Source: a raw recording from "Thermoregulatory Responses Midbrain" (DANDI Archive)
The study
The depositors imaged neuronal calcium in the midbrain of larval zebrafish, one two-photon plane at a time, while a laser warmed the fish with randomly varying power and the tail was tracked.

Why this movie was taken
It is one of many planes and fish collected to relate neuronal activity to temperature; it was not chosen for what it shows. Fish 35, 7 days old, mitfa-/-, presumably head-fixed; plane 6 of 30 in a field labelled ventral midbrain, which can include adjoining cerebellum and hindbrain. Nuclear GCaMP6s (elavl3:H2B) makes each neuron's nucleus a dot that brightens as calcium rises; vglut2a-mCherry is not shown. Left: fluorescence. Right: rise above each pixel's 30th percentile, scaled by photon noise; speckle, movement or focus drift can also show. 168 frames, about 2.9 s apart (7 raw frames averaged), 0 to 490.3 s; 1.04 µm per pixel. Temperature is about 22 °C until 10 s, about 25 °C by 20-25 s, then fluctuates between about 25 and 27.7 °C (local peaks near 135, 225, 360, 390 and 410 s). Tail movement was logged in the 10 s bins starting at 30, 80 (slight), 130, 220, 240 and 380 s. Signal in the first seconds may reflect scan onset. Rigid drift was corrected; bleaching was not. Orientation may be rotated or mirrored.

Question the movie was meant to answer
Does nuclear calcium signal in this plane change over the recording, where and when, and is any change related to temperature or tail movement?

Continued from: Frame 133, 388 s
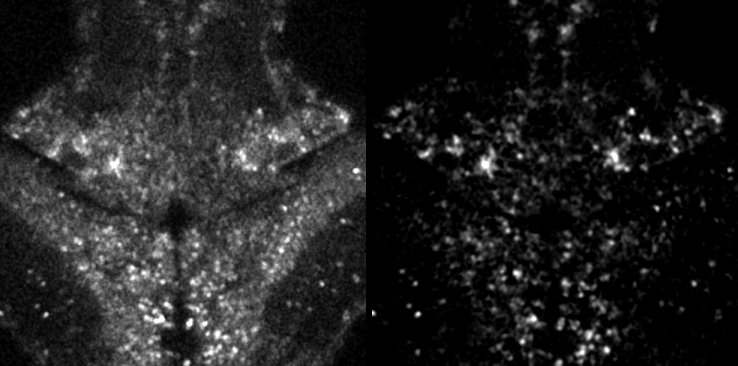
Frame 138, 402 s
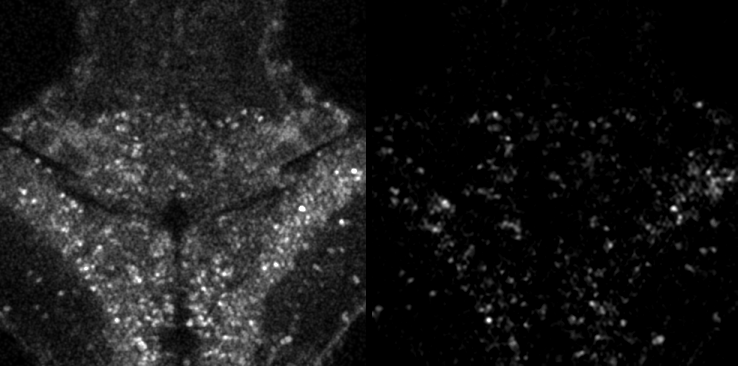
The fifth surge unwinds in the now familiar order. The hindbrain midline columns lose over half their signal by 390 s, close to the speed of nuclear calcium clearing, and are gone by 393 s, somewhat faster, so the brain is probably also settling back after the movement. Both medial cerebellar spots stay bright through the first step; by 393 s one becomes diffuse while the other shrinks to a compact nucleus, and both have largely faded by 396-399 s. This brief persistence in place modestly supports real calcium there.

Neurons in the middle of one tectal band rise at 390 s, with those across the midline close behind, then decline. A small arc beside the midline is still visible at 396-399 s. Similar sequences after earlier surges suggest delayed movement-related firing, but nuclei sharpening along the caudal side of the cerebellar clusters again allow a repeated return through the same layer.

By 402 s, neurons at the outer end of one band rise together with no movement logged. Temperature has just fallen from 27.5 °C at 390 s to 26.5 °C at 400 s, so this matches their earlier rises during cooling.

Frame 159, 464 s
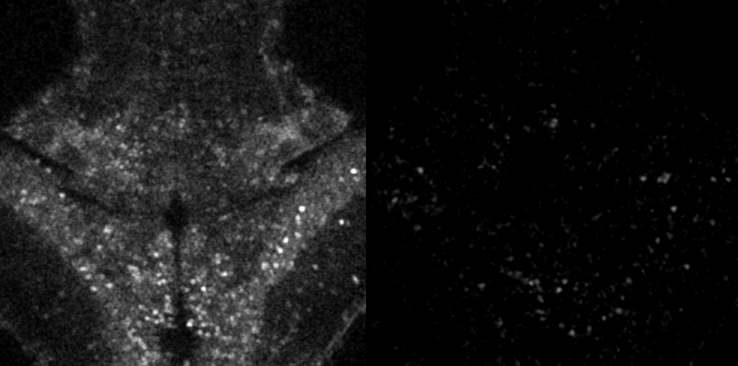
Neurons at the outer ends of both tectal bands brighten intermittently without any logged tail movement, each time after the fish cools. Those raised at 402-405 s have faded by 411 s, beside the 27.7 °C peak. They return at 420-426 s, more strongly than at any other time after the first seconds, mainly on one side with a weaker counterpart across the midline, as temperature falls from 27.6 to 26.0 °C in 10 s, one of the steepest drops in the recording. A smaller rise near 446-449 s follows the fall to 25.6 °C. A response to cooling is therefore the best explanation.

Depth may exaggerate the 423 s rise, because isolated nuclei beside the same band brighten with it, and the row of nuclei within that band stands out more at 411 and 435 s. But many nuclei in the outer bands brighten without neighbours being lost in exchange, which favours calcium.

A medial cerebellar spot on one side is raised at 411-426 s, just after the temperature peak, as it was after the 360 s peak, so some neurons here may follow warming. Nuclei flanking the rostral midline rise modestly at 429-435 s. No bilateral cerebellar surge is seen at 411 s or later, again favouring movement over warmth as its partner. By 464 s the plane is nearly quiet.

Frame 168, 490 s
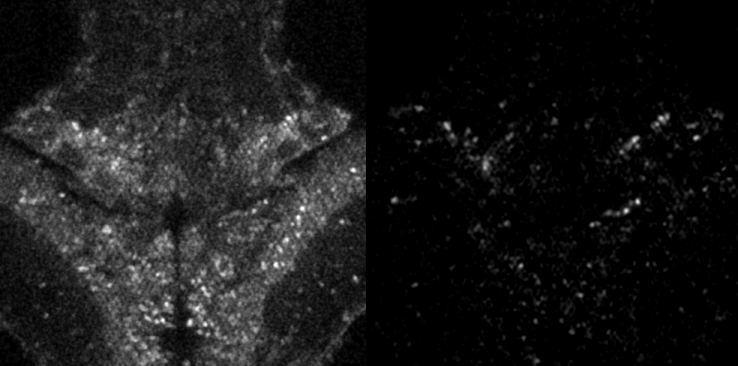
Neurons on both sides of the cerebellar region become active again as the recording ends, unevenly and with no logged tail movement. Temperature has a small peak of 26.4 °C at 470-475 s and is rising again by 490 s. A medial spot on one side is raised by 467-479 s and again at 487 s. Across the midline, the compact group that had been active before the fourth surge returns at 479 s and stays raised, and its partner rises more weakly from 482 s. The signals therefore overlap rather than clearly taking turns. The timing allows a weak warming response as well as spontaneous firing.

By 490 s the rise extends along both sides toward the lateral corners. It is not a sixth full surge, because the hindbrain midline columns stay dim and the bright row in one tectal band persists. It does show that partial bilateral activity can occur without detected swimming. Nuclei also soften at 490 s, so slight tissue movement may contribute. A chain of nuclei at the caudal edge of one tectal band appears at about 479-482 s, weakens, then returns; shared firing or a small depth shift could produce it. The outer ends of the tectal bands rise slightly near 484 s, at another brief temperature low.

Overall, the large surges follow logged movement, while outer tectal activity follows cooling; displacement still prevents reading every change as neural.

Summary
Each neuron carries GCaMP6s in its nucleus, so a bout of firing should brighten that nucleus and fade over seconds. The two dense bands are most likely the optic tecta, flanked by neuropil; behind them lies a broader region, probably cerebellum and rostral hindbrain. At 0 s many tectal neurons were raised before heating; most dimmed within 6-12 s, perhaps after a response to scan onset, and other fish in the dataset begin the same way.

Five bilateral surges swept the cerebellar region, at 38, 135, 223, 247-250 and 388 s, each in a bin with logged tail movement. Nuclei were exchanged across the plane in the same steps, so the swimming fish probably displaced its brain. Medial spots often faded in place at about the speed of nuclear calcium. Neurons in the middle of the tectal bands rose after several surges. Between surges, neurons at the outer ends of both bands brightened again and again as the fish cooled, and a compact group on each side of the cerebellar region stayed raised from about 50 s until the fourth surge, dipping after movements.

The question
Signal clearly changes, and two relations stand out. First, cerebellar surges (223 s shows one well) go with movement: all five fall in movement bins. Four also lie near temperature peaks, but peaks at 110, 265, 285, 360 and 410 s pass without one, so warmth may act by prompting swimming. Slight movement near 80 s brought no surge. Changes in layer, visible in the tectal bands at 223 s against 109 s, prevent equating surge size with calcium.

Second, outer tectal neurons follow cooling. Their rise tracks the rate of temperature fall about 6 s earlier (correlation about 0.7 outside the surges), with clear examples near 65, 182, 211, 300, 323, 348, 375, 404, 425 and 448 s, none in a bin with logged movement. Of 34 nuclei examined there, 26 shared this relation and none clearly opposed it, unlike the mixed changes a depth shift gives elsewhere. A cooling response is therefore likely, though heat-driven focus changes are not fully excluded. Absolute temperature is a poor predictor.

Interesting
1. Outer tectal neurons fade on a cool plateau (305-311 s) after rising during the preceding fall. They may signal the rate of cooling, a useful cue for a fish judging whether its swimming leads away from heat. Confidence is moderate; neurons in the tectum of other fish in this dataset show a similar relation. Controlled cooling steps with a calcium-insensitive nuclear marker would test it.

2. A compact group on each side of the cerebellar region stays raised together for about 200 s, sinks after each movement, and does not recover after the fourth. This could be persistent firing reset by swimming, or a small lasting change of layer. Confidence is low to moderate. Volumetric imaging with eye tracking, and fictive swimming in paralysed fish, would separate these.

3. A medial cerebellar spot on one side brightens just after the 360 and 410 s warm peaks without movement, but not clearly after those at 265 and 285 s. It may respond to warming when conditions allow. Confidence is low. Repeated identical warming pulses would test it.

